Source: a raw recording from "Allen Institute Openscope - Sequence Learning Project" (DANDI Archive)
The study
Head-fixed mice on a running wheel passively watch three 2 s greyscale natural movie clips (A, B, C) while two-photon microscopy images four visual cortical areas at two depths each. Random-order sessions come before and after training on the fixed sequence A-B-C. The study asks whether cortical neurons come to predict a learned sequence.

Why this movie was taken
One of many recordings, not chosen for its content; a random-order session with no earlier training on record. Awake male mouse 690567 (140 days; Cux2-CreERT2;Camk2a-tTA;Ai93), anteromedial visual cortex (AM), 175 µm deep, 39 min into the session. GCaMP6f in upper-layer excitatory neurons brightens when a cell fires. Left: fluorescence, fixed contrast. Right: same field, dF/F against each pixel's median in this clip, 0% (black) to +89% (white), more smoothed; flickering speckle is noise. 142 frames, 0-59.32 s, about 0.42 s apart, each averaging 4 raw frames, so brief events are blurred. Pixels 1.21 µm. Motion-corrected by the authors. Onsets (s): A -1.2, 6.8, 16.8, 34.8, 40.8, 44.8, 48.8; B 12.8, 20.8, 28.8, 38.8, 50.8, 54.8; C 2.8, 4.8, 8.8, 30.8, 36.8, 46.8, 58.8; grey 0.8, 10.8, 14.8, 18.8, 22.8-28.8, 32.8, 42.8, 52.8, 56.8. Mean running speed per 3 s: 2 cm/s at first, then 12-55.

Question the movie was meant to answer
Which cells change brightness, when, and is there any relation to clips, grey screen or running?

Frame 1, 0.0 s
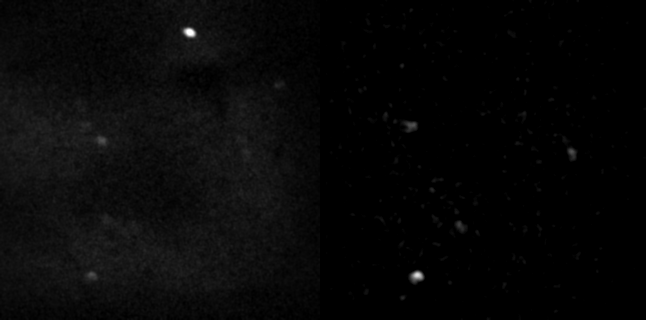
Layer 2/3 excitatory neurons of area AM, a higher visual area, are being filmed about 175 µm below the surface of the brain. They receive input from primary visual cortex, other cortical areas and thalamus, while local inhibition keeps their firing sparse. Spikes open calcium channels and the calcium brightens GCaMP6f, which fades over several hundred milliseconds, so each glow is a blurred record of recent spiking. In other work, running and arousal also change the gain of mouse visual cortex. The clips come in random order to an untrained mouse, so this movie can test responses to clips, grey or running, but not a learned A-B-C prediction.

At this moment clip A has been on for 1.2 s and the mouse is barely moving. Few neurons are active: one soma low in the field stands well above its own median, and about three others are weakly raised. The brightest soma, near the top, shows almost no dF/F, so its usual level is high; it may fire steadily, overexpress the indicator or be unhealthy. The diffuse haze is probably neuropil and out-of-focus cells, and the darker patches may be vessel shadows. One frame cannot tie any of this activity to clip A.

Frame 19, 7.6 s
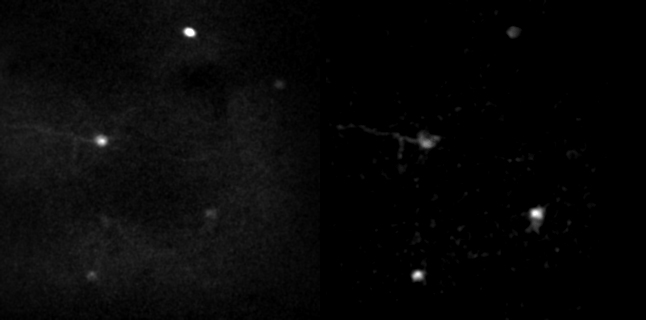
Different small groups of AM neurons are taking turns firing, so the layer stays sparse through grey, C and A. After grey begins at 0.8 s, the upper-right soma is strongly raised at 1.3 and 2.5 s, then fades through the first C. That is slow for GCaMP6f, so it probably kept spiking for a while. The steadily bright top soma also rises, with a process lighting beside it, and jumps again with its process at 5.5 s, 0.7 s into the second C. This weakens my suggestion that it is unhealthy. A soma on the lower margin is weakly raised about 1 s into the first C and more faintly in the second, a tentative C cell.

With A back on for 0.8 s, the low soma seen during the first A is bright again, having been quiet through grey and C. Two showings make A a candidate driver, across slow and faster running, but chance remains possible. A mid-left neuron lights along a branching process, probably a dendrite carrying calcium from back-propagating spikes or local dendritic events. A third soma, at lower right, joins them; neither was clearly active during the first A.

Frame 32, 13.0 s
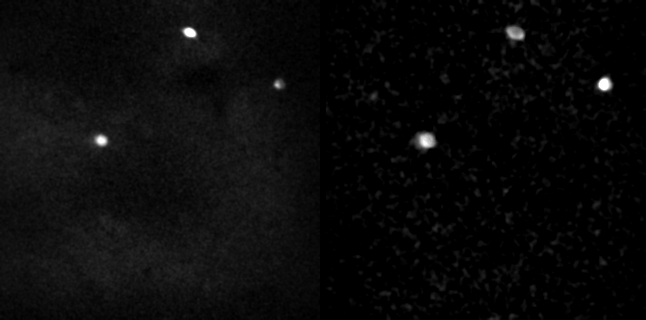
A has begun to recruit neurons in turn, and two others now repeat their earlier activity during grey. The low and lower-right somata are fading by 8.0 s and gone by 8.4 s, while at 8.0 s two further somata appear, one below centre and one on the right. Both of these were also weakly raised in the first A, so A may engage different cells at different moments. A soma just below the mid-left neuron lights briefly late in A. The mid-left neuron is raised again by 8.8 s, just as C starts, so this burst probably began in late A; it fades by 10.1 s.

Grey returns at 10.8 s. By 11.4 s the mid-left soma is strongly raised with its process faintly lit, the top soma and its processes brighten, and the upper-right soma begins a rise that peaks at 12.2 s. The upper-right and top cells also rose in the first grey, which followed A during slow running; this one follows C during faster running. Neither the preceding clip nor speed alone explains both, though two trials could coincide. The mid-left cell, active in A, C and grey, looks less selective.

At 13.0 s B is only 0.2 s old, so the remaining glow is probably mostly calcium signal left over from grey.

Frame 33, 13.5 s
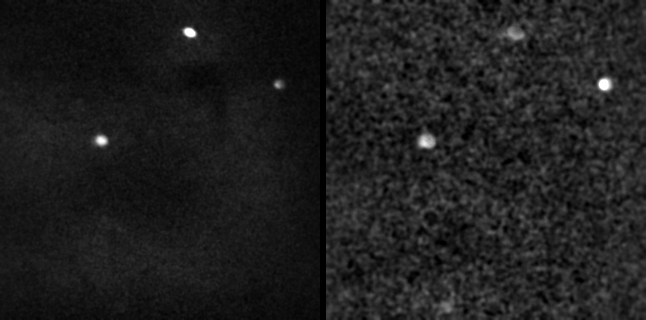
The neurons that fired in grey are now clearing calcium, and no soma is clearly recruited as B reaches 0.7 s. The mid-left and top neurons both lose dF/F. The upper-right neuron has been dimming steadily since its peak at 12.2 s and loses nearly a fifth of its own signal in this step. It stays above the top of the dF/F scale only because its event in grey was so large, so nothing suggests fresh spiking in B. A patch near the bottom edge is barely raised, too weak to call a response.

Within one frame the whole field also brightens, raw haze and dim margins alike, by nearly the same absolute amount everywhere. Calcium in neuropil, the mesh of dendrites and axons, should add most where labelled tissue is brightest. An equal addition fits stray light from the stimulus screen instead. The field has also darkened late in each A and C and held steady in grey, as clip brightness would make it do. In another visual area of this mouse, recorded while it stood still, B adds the same even step, so neither running nor activity particular to AM is needed. I therefore do not read this as a population response.

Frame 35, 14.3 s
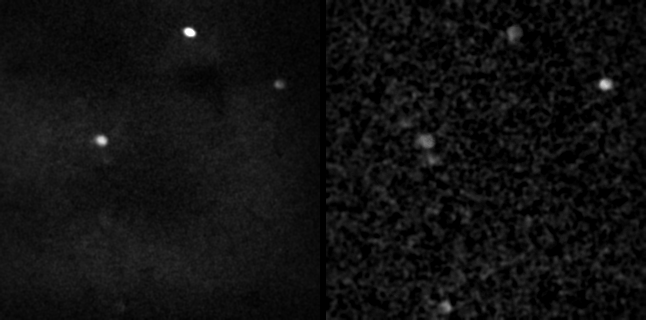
The upper-right neuron is well into the decay of its grey-period event: its soma drops back below the top of the dF/F scale by 1.5 s into B and has lost about 60% of its peak signal in 2 s. The decline is smooth since 12.2 s, with no plateau in B, and has about the same pace as after the first grey. Its strong firing therefore probably ended in grey, with tapering spikes or slow calcium clearance afterwards. The mid-left neuron keeps fading. The neighbouring soma just below it, which lit during the second A, is weakly raised.

Near the bottom edge, a compact soma has strengthened from the weak patch at 0.7 s and is moderately raised at 14.3 s, making it a tentative late-B cell on one trial. A small spot up and left of the mid-left soma is weakly raised at the same moment. The field-wide rise fades within 0.8 s and the dim margins fade with it, as expected if the clip itself is getting darker.

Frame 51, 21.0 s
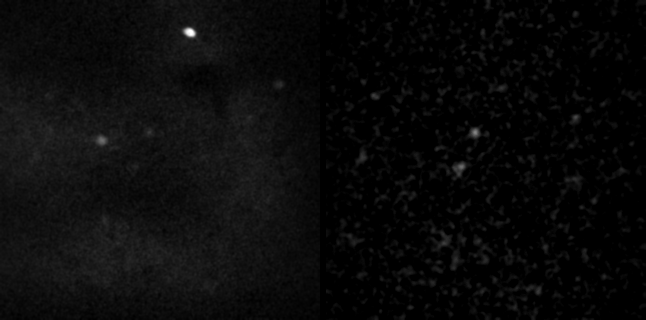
A small group of AM neurons fires again during A, which strengthens the case for clip-driven cells. At 17.7 s, 0.9 s into A, what appears to be the same low soma is raised for the third A, with the lower-right soma and a small cell near the upper-right neuron. By 18.1 s these have faded and the below-centre and right somata are raised instead, in the same order as in the second A. All are gone by 18.9 s, so the clip probably drives a brief sequence.

A separate upper-left soma, not seen before, lights at 14.7 s, 1.9 s into B, and lingers to 15.1 s, as grey begins. It could be a late-B or a clip-offset cell.

I earlier called the mid-left and upper-right neurons candidate grey or offset cells; neither rises anew in the next two greys, so that now looks weak. The mid-left soma instead dims for several seconds in raw fluorescence, even after its dF/F vanishes. Its clip median is therefore high, and slowing spiking or slow calcium clearance could explain the decline. A soma beside it glows faintly late in one grey, is absent during A, then returns in the next grey and is clear at 20.6-21.0 s, with another cell just below. B is only 0.2 s old, so their activity probably began in grey.

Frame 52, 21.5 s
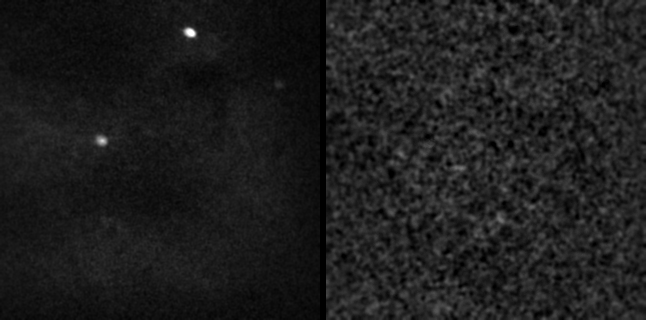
The mid-left neuron probably fires as B reaches 0.7 s: its own signal about doubles in one 0.4 s step. It barely shows in dF/F because the cell's median over the clip is high, after long bursts. It did not rise at this point in the first B, but was then still clearing a grey-period burst, so one trial cannot tie it to B.

Other cells are winding down. The soma beside it has been falling since 20.6 s and has lost about half its remaining signal in this step, a rate ordinary calcium clearance explains. The cell below it is only slightly dimmer than at 21.0 s once the brighter background is allowed for. The tissue does not visibly shift sideways, so a depth shift is not needed to explain these changes.

The field-wide rise recurs with B at the same moment as before, and again the haze and the dim margins brighten by equal amounts. Screen light explains that evenness; neuropil calcium would not reach the dim margins so strongly. It also raises the noise, which hides weak cells. No other soma clearly begins responding to B.

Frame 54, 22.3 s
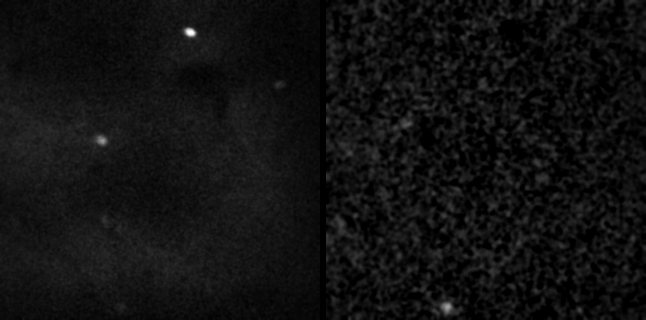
A soma near the bottom edge now fires late in B for a second time, making it the best B candidate so far. It starts to rise by 21.9 s, 1.1 s into B, and is stronger at 22.3 s, with a faint soma appearing in raw fluorescence. What looks like the same cell rose at about this point in the first B, so a later feature of the clip may drive it rather than B's onset. A small spot up and left of the mid-left soma, also weakly raised at this point in the first B, recurs too and may be a second late-B cell. Two trials, both during running, could still coincide.

The field-wide rise fades within 0.8 s, as in the first B. The repeated timing and the equal change in dim margins fit the clip's brightness reaching the detector. The mid-left neuron dims again and, like the top neuron, falls below its median, so its spiking at 21.5 s was probably brief. Neighbouring cells do not return, as expected if they had simply stopped firing and cleared their calcium.

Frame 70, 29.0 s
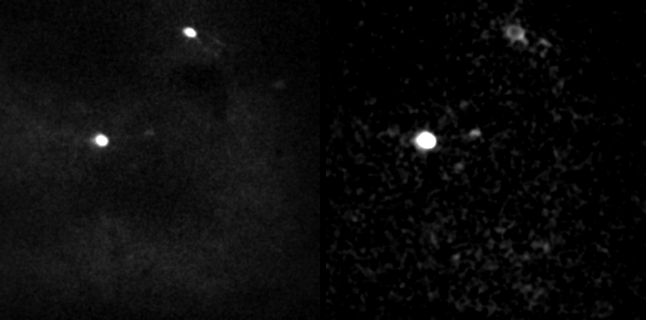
The mid-left neuron fires in two separate episodes during one unbroken grey screen, so something other than a visual change probably drives at least the second. It rises by 23.1 s, 0.3 s after B ends, and is strongly raised at 23.6 s with several processes lit, which fits calcium spreading into dendrites during a burst. The processes fade first and the soma is near baseline by 26.9 s, then rises again at 27.8 s and peaks near 28.6 s. Its first episode partly revives the grey or offset idea, but the second points to ongoing network activity or changes in running or arousal.

A soma to its right rises as the first episode wanes, peaks near 26.1 s and fades, then rises again at 28.2 s alongside the mid-left neuron's second burst. The two may share input, but their first peaks are seconds apart, so neither clearly drives the other.

The upper-left soma lights at 22.7-23.1 s, from 1.9 s into B, just as it did at the end of the first B. The bottom-edge B candidate fades after B and stays quiet in grey.

The top neuron begins to rise at 28.6 s and its process is bright at 29.0 s. B is then only 0.2 s old, so this spiking probably began in grey.

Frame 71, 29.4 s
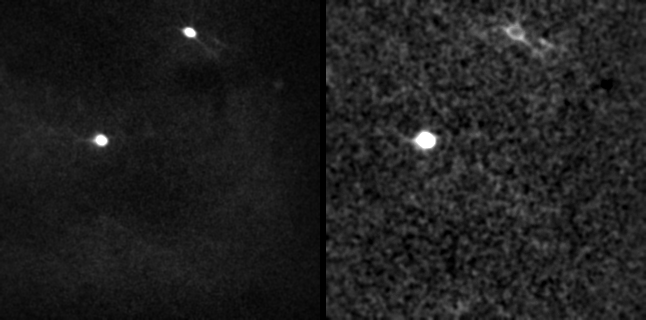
No new AM soma responds to B at 0.6 s; the active cells are carrying over events that began in grey. The mid-left soma stays saturated and changes little in raw fluorescence, with a process showing on its far side. The top neuron's thin process is distinct and its soma is still brightening, so calcium has probably spread into its dendrites during the burst that began at 28.6 s. The small soma to the right of the mid-left neuron is lost in this step, but it has been falling since 28.2 s at a steady pace, so calcium clearance explains it without a depth shift. The upper-right soma sits below its median.

The field-wide rise has now accompanied all three showings of B, each time about 0.6-0.7 s in. The raw haze and the dim margins brighten by the same absolute amount, so screen light from a bright part of the clip is the best explanation. Neuropil could still add a small response underneath, but this signal cannot show it.

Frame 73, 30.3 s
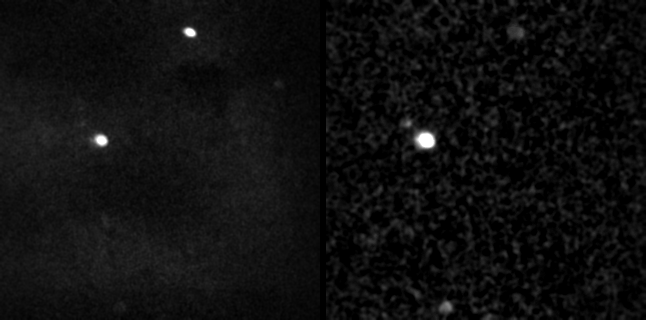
The soma near the bottom edge fires late in B for a third time, the strongest B relation so far. It is barely raised 1.1 s into B and clearly raised at 1.5 s, when it also appears faintly in raw fluorescence. That delay closely matches the first two showings, so a late feature of B probably drives it. All three Bs followed grey during running; the B due at 38.8 s follows C, so it can test whether grey matters. The small spot above and to the left of the mid-left soma is also raised at 30.3 s for the third B, so it may be a second, fainter late-B cell.

The mid-left soma stays saturated while slowly dimming, so it is still spiking or its calcium is clearing slowly; its process fades within 0.4 s. The top neuron's process fades too. Thin dendrites clear calcium faster than somata, so both are probably past the peak of their bursts.

The field-wide rise again fades within 0.8 s, in step with the clip and equally in the dim margins, as screen light would.

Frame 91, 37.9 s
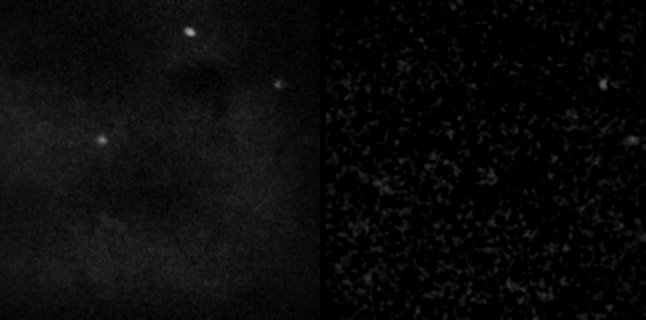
Two repeatable clip responses return in this stretch. The upper-left soma lights at 30.7-31.1 s, from 1.9 s into B, for the third B. C follows this time instead of grey, so grey onset is not what drives it; a feature at B's end, or B's offset, remains.

With the fourth A, what look like the same low and lower-right somata are raised 0.5-1.0 s in, with a small cell near the upper-right neuron. The below-centre and right somata peak at 36.2 s, and nearly all have faded by 36.6 s. The order matches earlier As, and running had slowed to about 12 cm/s, so the response does not need fast running. A soma just below the mid-left neuron is raised late in A, roughly when it lit in the second A, but it also rose weakly in B, so it is only a tentative late-A cell.

The upper-right neuron begins rising in A, strengthens by 36.6 s and is fading in C, so grey alone does not drive it. The mid-left neuron reaches baseline only by 34.1 s. The top neuron loses nearly half its raw fluorescence between 32.0 and 37.9 s, so its usual brightness probably reflects tonic spiking that has now slowed. Field-wide drops late in C and A follow the clips' brightness, as screen light would.

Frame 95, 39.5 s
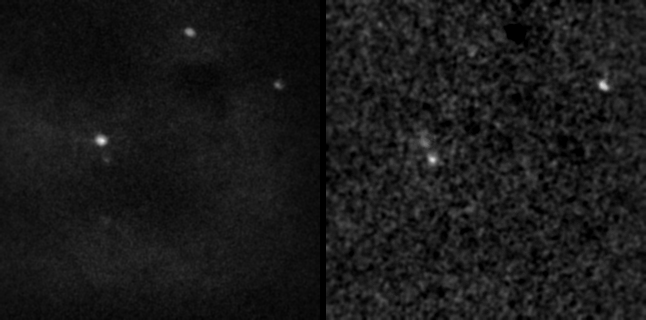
A few AM neurons fire around the change from C to B. The soma just below the mid-left neuron is weakly raised late in C, nearly gone 0.3 s into B and strongly raised at 0.7 s, which fits two brief bursts. The mid-left soma starts to brighten at 39.1 s and nearly doubles its own signal by 39.5 s; it did the same at this point in the second B. In the other two Bs it was still bright from grey, so an early-B response could have been hidden. The upper-right neuron also roughly doubles by 0.3 s into B and then holds. The tissue does not visibly shift sideways, so these look like spiking rather than movement.

The top neuron is far below its median, with about half the raw fluorescence it had at 32 s, so it is probably firing much less than usual. A small spot just below it lights at 38.3 s, late in C, as one did late in the previous C. A low soma is raised only at 39.1 s, too briefly to assign to B.

The field-wide rise accompanies B for a fourth time, now after C, and again reaches dim margins equally, as screen light would. The bottom-edge B candidate is not yet due.

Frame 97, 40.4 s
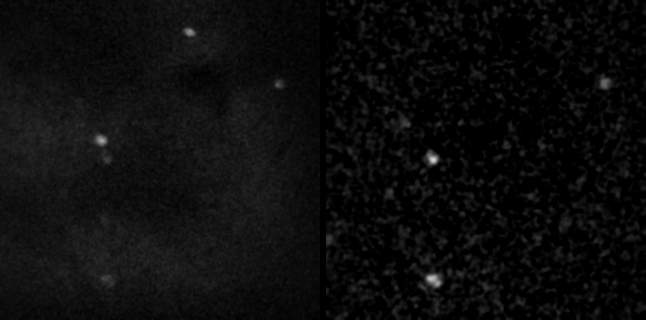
A different neuron fires late in this B, and the bottom-edge neuron fails the test I set. The soma that is strongly raised at 1.6 s, and visible in raw fluorescence, lies about 35-40 µm up and left of the bottom-edge neuron and was silent in the first three Bs. It sits next to the low A-responsive soma but is a separate cell. The bottom-edge neuron itself stays at baseline, so it has responded in three of four Bs. This B is the first to follow C, so the preceding stimulus may matter, but cortical neurons often fail on single trials. Whether running is needed remains untested. The small spot above and to the left of the mid-left soma recurs, now weakly raised late in all four Bs, so it may be a second, fainter late-B cell.

The soma just below the mid-left neuron stays raised while the mid-left soma dims back and the upper-right neuron fades. That persistence favours real spiking in the lower soma and calcium clearance in the other two. The field-wide rise fades again, in step with the clip.

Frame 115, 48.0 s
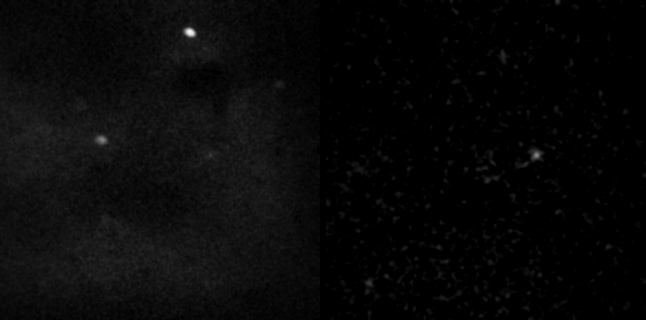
AM's upper-left neuron fires at the end of B for the fourth time, and the A group fires in both new showings of A. The upper-left soma is strongly raised at 40.8 s, 2.0 s after B began, and stays bright to 41.2 s. This B was followed by A, earlier ones by grey or C, so B itself probably drives it. In the first A the low soma, weaker lower-right soma and a small cell near the upper-right neuron are raised at 0.8 s, then the below-centre and right somata at 1.3 s. The same cells return 0.6-1.1 s into the next A and are mostly gone by 1.9 s. The low soma has now been active in all six As, including the near-still first one, so a feature of A probably drives it.

The mid-left neuron fires strongly in the first A, with calcium spreading into its processes, then fades through grey and stays quiet in the second, so A alone does not explain it. The top neuron recovers sharply with its process at 43.3 s, 0.5 s into grey, after its long dim spell. A soma on the lower margin is raised 0.7 s into C, as in earlier Cs, and by 1.2 s a soma right of centre stands out.

The field-wide drop late in A follows the clip's brightness.

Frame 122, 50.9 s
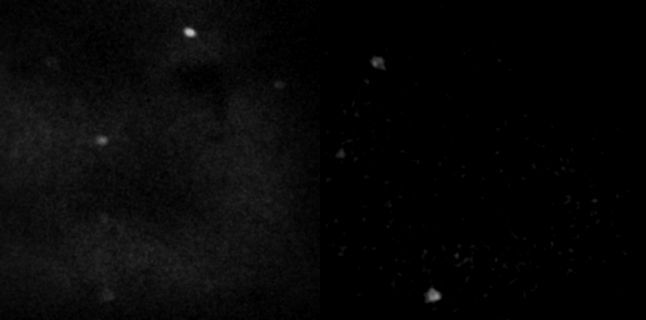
The A-responsive group fires again on the seventh A, and in the same order. At 49.6 s, 0.8 s into the clip, the low soma and, more strongly, its lower-right companion are raised, with the small cell near the upper-right neuron. The pair is gone by 50.1 s, and the below-centre and right somata are raised instead, as in earlier As. A therefore recruits different cells at different moments, probably as successive features of the clip pass. A further lower-right soma already raised at 48.8 s is too early for A to have driven it, so it probably fired in late C. The small spot below the top neuron also lit late in C, as in the two Cs before.

At 50.9 s, only 0.1 s into B, a bottom-edge soma is clearly raised after a weak rise at 50.5 s, and an upper-left soma also appears. Both probably began firing in late A. The first lies about 19 µm from the late-B neuron, which is at baseline, and the second about 30 µm from the upper-left neuron that fires at the end of B. Both are therefore neighbours, and the late-B cells keep their selectivity.

Field-wide dF/F falls late in both C and A as the clips darken.

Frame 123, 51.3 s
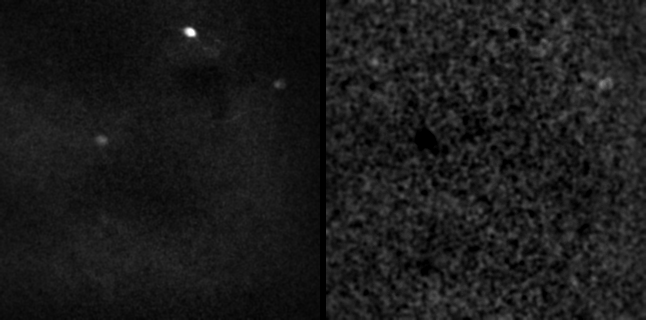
The top and upper-right neurons probably fire as B reaches 0.5 s, while cells active at the end of A clear their calcium. The top soma brightens sharply in raw fluorescence and its thin process becomes distinct, which fits calcium spreading into a dendrite. The upper-right soma more than doubles its own signal, though the brightened field makes it look only weakly raised in dF/F. These two often rose together in grey, so this could be an ongoing network event rather than a response to B.

The bottom-edge soma loses about three quarters of its signal in this step and the upper-left soma fades too. A-responsive neurons lose their signal as quickly, so this is ordinary clearance and no depth shift is needed. The mid-left soma stands out below its median, so it is probably firing less than usual.

The field-wide rise accompanies B for a fifth time. Haze and dim margins brighten together by about the same amount, as screen light would. The late-B responses are not yet due.

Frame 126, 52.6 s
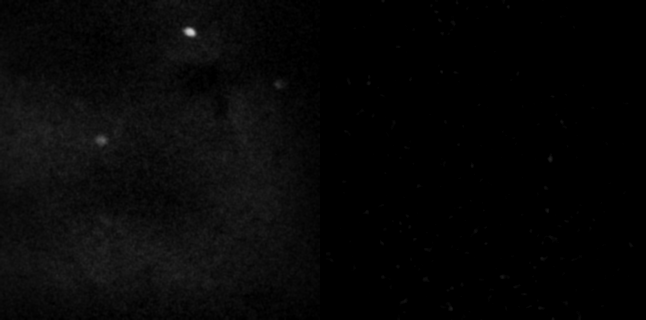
The bottom-edge neuron fires late in B again, for the fourth time in five showings; only the B at 38.8 s lacked it. It is not evident 0.9 s into the clip and becomes a distinct soma at 1.4 s, close to its earlier delay. This B followed A, so a preceding grey screen is not required. The soma lit just before this B was a neighbour, so it does not count against this cell's preference for B.

By 52.6 s, 1.8 s into B, almost the whole field falls below its median, and even that soma is reduced to a trace. Its calcium is probably clearing, but the drop also hides weakly active cells. A fall this sudden and even, reaching the dim margins, fits the screen darkening at the end of the clip and not calcium clearance from neuropil.

The upper-right neuron's dF/F signal is no longer visible by 51.7 s, so its firing at 51.3 s was brief, and the mid-left neuron stays below its median. Neither gives a sustained response to B.

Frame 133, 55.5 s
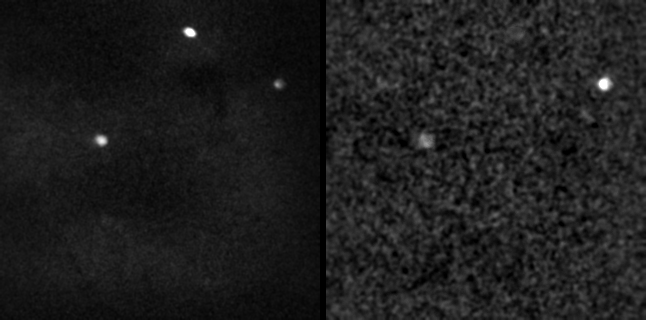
Several AM neurons fire close together early in this grey screen. The upper-left soma lights first, at 53.0 s, 0.2 s after B ends, and soon fades. It has now fired around the end of all five Bs, whether grey, C or A came next, so it belongs with B and not with grey. The mid-left neuron starts rising at 53.0 s; by 53.4 s it and the top neuron are raised with their processes, and by 53.9 s the upper-right soma is strongly raised. The same three rose together in the grey at 10.8 s, which followed C, but other greys did not recruit them all. Shared input at some grey onsets, or an arousal change, could explain this, and it revives the grey or clip-offset idea for these three.

The mid-left processes fade before the soma, as in its earlier burst, while the upper-right soma peaks near 54.3 s and declines smoothly into B.

At 55.5 s, 0.7 s into B, the field-wide rise recurs for the sixth of six Bs, equal in dim margins and tissue, as screen light would be. Two small somata right of the mid-left neuron fade over this step and the one before, which calcium clearance explains. No soma is newly recruited by B, and the bottom-edge neuron is not yet due.

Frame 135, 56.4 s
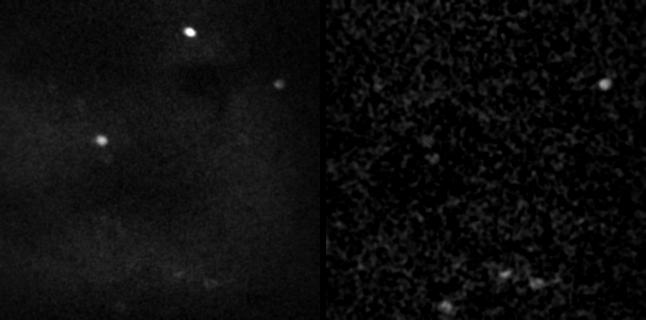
The bottom-edge neuron fires late in B again, now in five of six showings, which leaves a late feature of the clip as its most likely driver. Its soma is not evident 1.2 s into B but is distinct at 1.6 s, even though the field around it is falling. Two somata to its right also become active in that step and show in raw fluorescence. Neither was active at this point in the earlier Bs, so they are probably chance events on this trial. Neither is the lower-right A-responsive cell, which lies well above them.

The upper-right neuron dims in both signals, so its spiking has probably slowed or stopped after its grey-period event, as in the first B. The mid-left soma's dF/F also fades. The soma just below it is weakly raised at 1.2 s and persists, more faintly than in the fourth B, but its activity outside B makes it a poor B candidate. Field-wide dF/F drops again late in B as the clip darkens.

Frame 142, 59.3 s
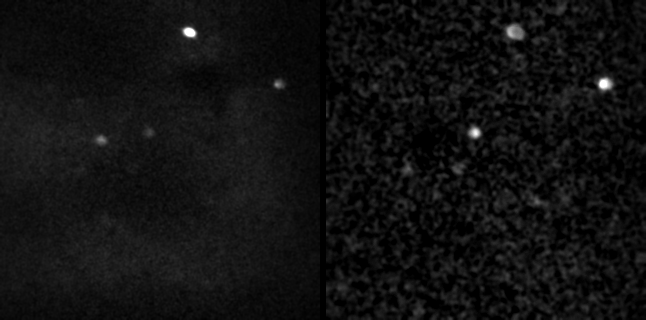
AM's upper-left neuron fires at the end of B for the sixth time in six, its strongest event yet. It is silent through most of B and strongly raised at 56.8 s, 2.0 s after B began, then fades in grey. Earlier Bs were followed by grey, C or A, so a feature at B's end, or B's offset, probably drives it. It is distinct from the fainter spot near the mid-left soma. The low A soma is also weakly raised at 56.8 s, its only sign of activity outside A.

In grey, the upper-right neuron rises to saturation and the top neuron brightens with its processes by 57.2 s; both are still bright 0.5 s into C, when the top neuron's processes have faded. These two repeat their last grey event without the mid-left neuron, which dims below its median, so the three are not a fixed group. What is probably the soma that peaked near 26.1 s fires by 57.6 s, then weakens 0.5 s into C as field-wide dF/F rises. No strong new C response appears.

Overall, the A group, the upper-left neuron and the bottom-edge neuron have the firmest clip relations. Grey activity is inconsistent, and running's role remains unresolved.

